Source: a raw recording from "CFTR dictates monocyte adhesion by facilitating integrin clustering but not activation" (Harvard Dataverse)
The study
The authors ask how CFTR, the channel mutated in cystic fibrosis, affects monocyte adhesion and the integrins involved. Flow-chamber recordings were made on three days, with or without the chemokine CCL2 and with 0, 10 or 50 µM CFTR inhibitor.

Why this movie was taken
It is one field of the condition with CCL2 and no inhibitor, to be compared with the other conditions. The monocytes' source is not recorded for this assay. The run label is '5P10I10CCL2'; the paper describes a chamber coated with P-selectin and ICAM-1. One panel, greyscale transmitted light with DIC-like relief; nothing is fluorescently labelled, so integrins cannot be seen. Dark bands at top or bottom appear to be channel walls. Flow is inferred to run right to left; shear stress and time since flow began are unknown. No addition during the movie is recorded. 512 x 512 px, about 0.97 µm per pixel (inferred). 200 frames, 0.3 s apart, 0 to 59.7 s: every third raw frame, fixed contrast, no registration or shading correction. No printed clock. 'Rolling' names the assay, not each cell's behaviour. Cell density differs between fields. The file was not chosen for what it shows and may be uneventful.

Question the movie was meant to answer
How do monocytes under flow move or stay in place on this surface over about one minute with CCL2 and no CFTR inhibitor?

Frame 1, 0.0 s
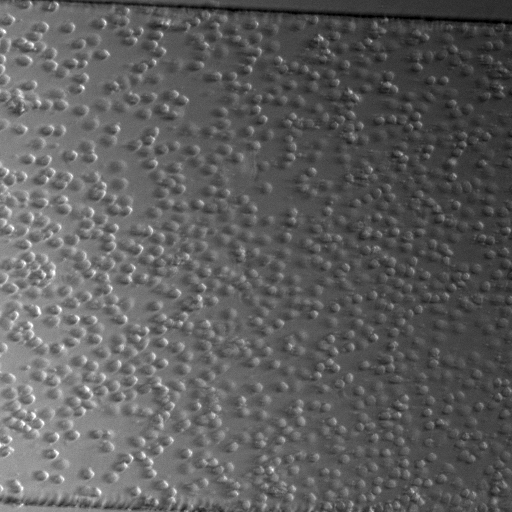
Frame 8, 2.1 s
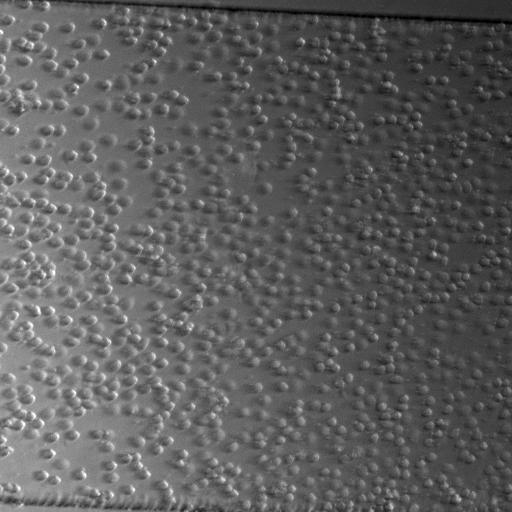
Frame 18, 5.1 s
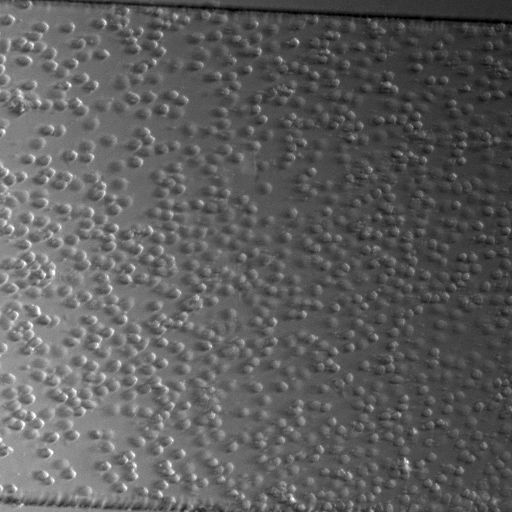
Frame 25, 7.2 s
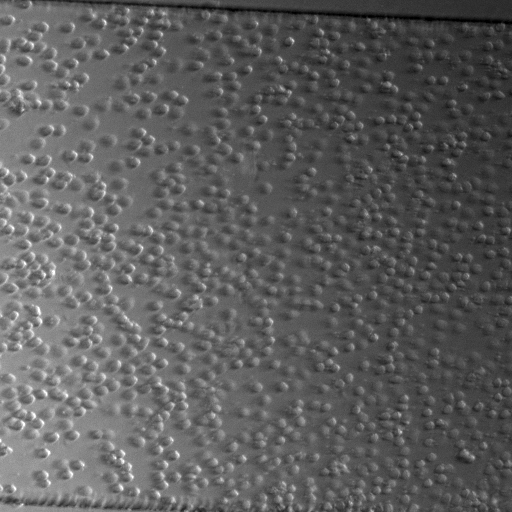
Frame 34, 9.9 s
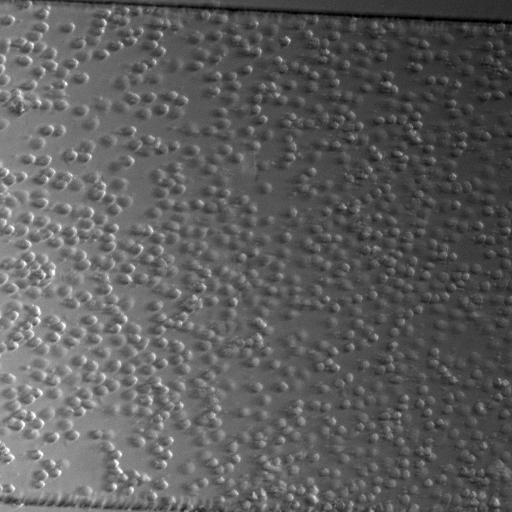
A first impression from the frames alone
Release falls mainly on recently arrived cells. Measured in the notes: of more than 700 cells in place for at least 10 s, only about one to three are lost in 2 to 4 s, while about 5 to 10% of all cells shift or leave per 2 s. Fresh captures fail abruptly, for example within 0.3 s near 34 s. Inference: adhesion may strengthen over seconds after landing, as expected if CCL2 signalling recruits or extends more β2 integrin. A fixed mixture of strong and weak cells would give the same pattern because weak cells leave first. A release curve against residence time could be more informative about CFTR than percent arrested.

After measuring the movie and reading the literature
New cell stops fail soonest, chemokine or not
In all six movies, white blood cells that had just stopped were 13 to 91 times likelier to move off each second than those in place over 12 seconds, with or without the chemokine; a blend of brief pauses and firm arrests explains this without any grip growing stronger, though growing grip is not excluded.

Untested first: integrins are unlabelled, blockade is impossible, and main has only four usable cells with repeat stops over 8 px apart (0 of 4 positive). The proposed cause therefore cannot be tested in the movie that suggested it.

The observation is real. Monocytes on a surface described as P-selectin and ICAM-1 roll, pause or arrest. In main, after a refocus at frames 51-57 was cut out, 308 new stops gave 114 releases: 0.20 per second under 1.5 s in place, about 0.008 beyond 12 s. The early-to-late ratio is 16 (95% interval 10-31), or 9.6 if every ambiguous ending counts as a release. All six movies show it (ratios 13-91), including two of two without CCL2. It is not specific to CCL2. The reader's contrast mixed abrupt losses of old cells (1.4 per 2 s) with any shift; old cells make 7.6 departures per 2 s over 1.5 px. Only 11 of 47 earliest releases in main are abrupt; most are a return to rolling.

Strengthening is not needed. A mixture of pauses and arrests reproduces 35 of 36 hazard bins, as the reader's own refutation asked. Completed successive pauses divide their time as constant rates predict; one ageing model is disfavoured in three of four movies. Other ageing shapes remain possible, and close pairs lean toward longer second stops (29% vs 18%).

Are weak and strong holds different cells? Unresolved. Stops over nine times the previous occurred in 41 of 158 cells, against about 15% for fixed cells (p=0.0003); in 22 of 76 without close neighbours (p=0.0017). At over 8 px this drops to 24 of 113 (p=0.053), and time-reversed pairs look alike (22 of 122). Jitter in place or identity swaps may feed the excess.

Could the data handling produce it? Every third raw frame was used, so stops below 0.6 s are invisible and fast exits may be blurred; that hides the earliest releases rather than creating a fall after 0.6 s. The 60 s limit is handled by censoring. Chopping slow rolling into pauses adds to the short class. No projection or averaging was involved.

Neighbour contact had mixed effects, but isolated stops show the fall. Condition differences rest on one or two fields each.

The paper could not be opened; its record mentions no release curve. The nearest paper opened, PMC3656870, found two bond populations in CCL2-stimulated monocytic cells by AFM. What remains new is the release curves, largely expected from known rolling and arrest.

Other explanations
1. Strengthening within a stop by CCL2-driven β2 integrin (about 20% for strengthening of any kind as main cause; under 10% for CCL2 as necessary). For: the falling hazard; strengthening is established for leukocytes; unfiltered close pairs are asymmetric, next stop longer 29% vs 18% reversed, p=0.0009. Against: same fall in 2/2 movies without CCL2; over 8 px apart forward 24/113 and reversed 22/122 are alike; no lengthening, second-stop share 0.49-0.54. Not excluded; integrins are unseen.
2. Fixed weak and strong cells: a version of the blend. Fits the population curve. Against it, 41/158 long second stops; for it, 24/113 at over 8 px is compatible. Not excluded.
3. Neighbours. Mixed: contact stops release faster in main (0.133 vs 0.085/s early) but slower early in CCL2+50 µM (0.317 vs 0.458) and no-CCL2 f2 (0.463 vs 0.562). Contact may alter rates, but the fall remains among isolated stops in 5 of 5 other movies and, with no late events, in main.
4. Thresholding or tracking. Chopped slow rolling feeds the short class, and identity swaps feed long second stops. Changing the speed limit and counting ambiguous endings as releases keep the fall. Not the sole cause.
5. Refocus: excluded for main by segmenting.

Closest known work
Nearest opened: PMC3656870 (passages): THP-1 monocytic cells on VCAM-1 with MCP-1/CCL2 by AFM; two populations of α4β1 complexes and a large adhesion rise within 100 ms. Same: monocytic cells, CCL2, weak and strong holds. Differs: AFM, VCAM-1, no release against time under flow.
PMC3392659 (passages opened): review; integrin clustering and kindlin-3 support adhesion strengthening of arrested neutrophils in shear. Same: the proposed cause. Differs: mainly neutrophils; no mixture test seen.
PMC13685610 (passages opened): follow-on paper on integrin clustering; rolling by P-selectin then β2/ICAM-1 arrest. No residence curve in passages seen.
PMC13115945 (abstract only): melanoma rolling and arrest on VCAM-1 without chemokine.
Left as new: only the measured release curves for these monocytes in these conditions. Searches for arrest-duration distributions found no direct match, weak evidence of absence.

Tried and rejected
First stop definition (2.5 px anchor) chopped slow rollers; replaced by a speed rule. A patch filter discarded many close stop pairs; replaced by 4 and 8 px minimum distances. My first null of 10% for the 9-fold test was too low; simulation with frame time gives up to 15%, and the claim that fixed cells are excluded was withdrawn. The claim that neighbour contact never lowers release was withdrawn. Example strips include convincing single cells and crowded ones where a swap is possible. Second and third stops were not safer than first ones in most movies, but that set is selected for weak cells.

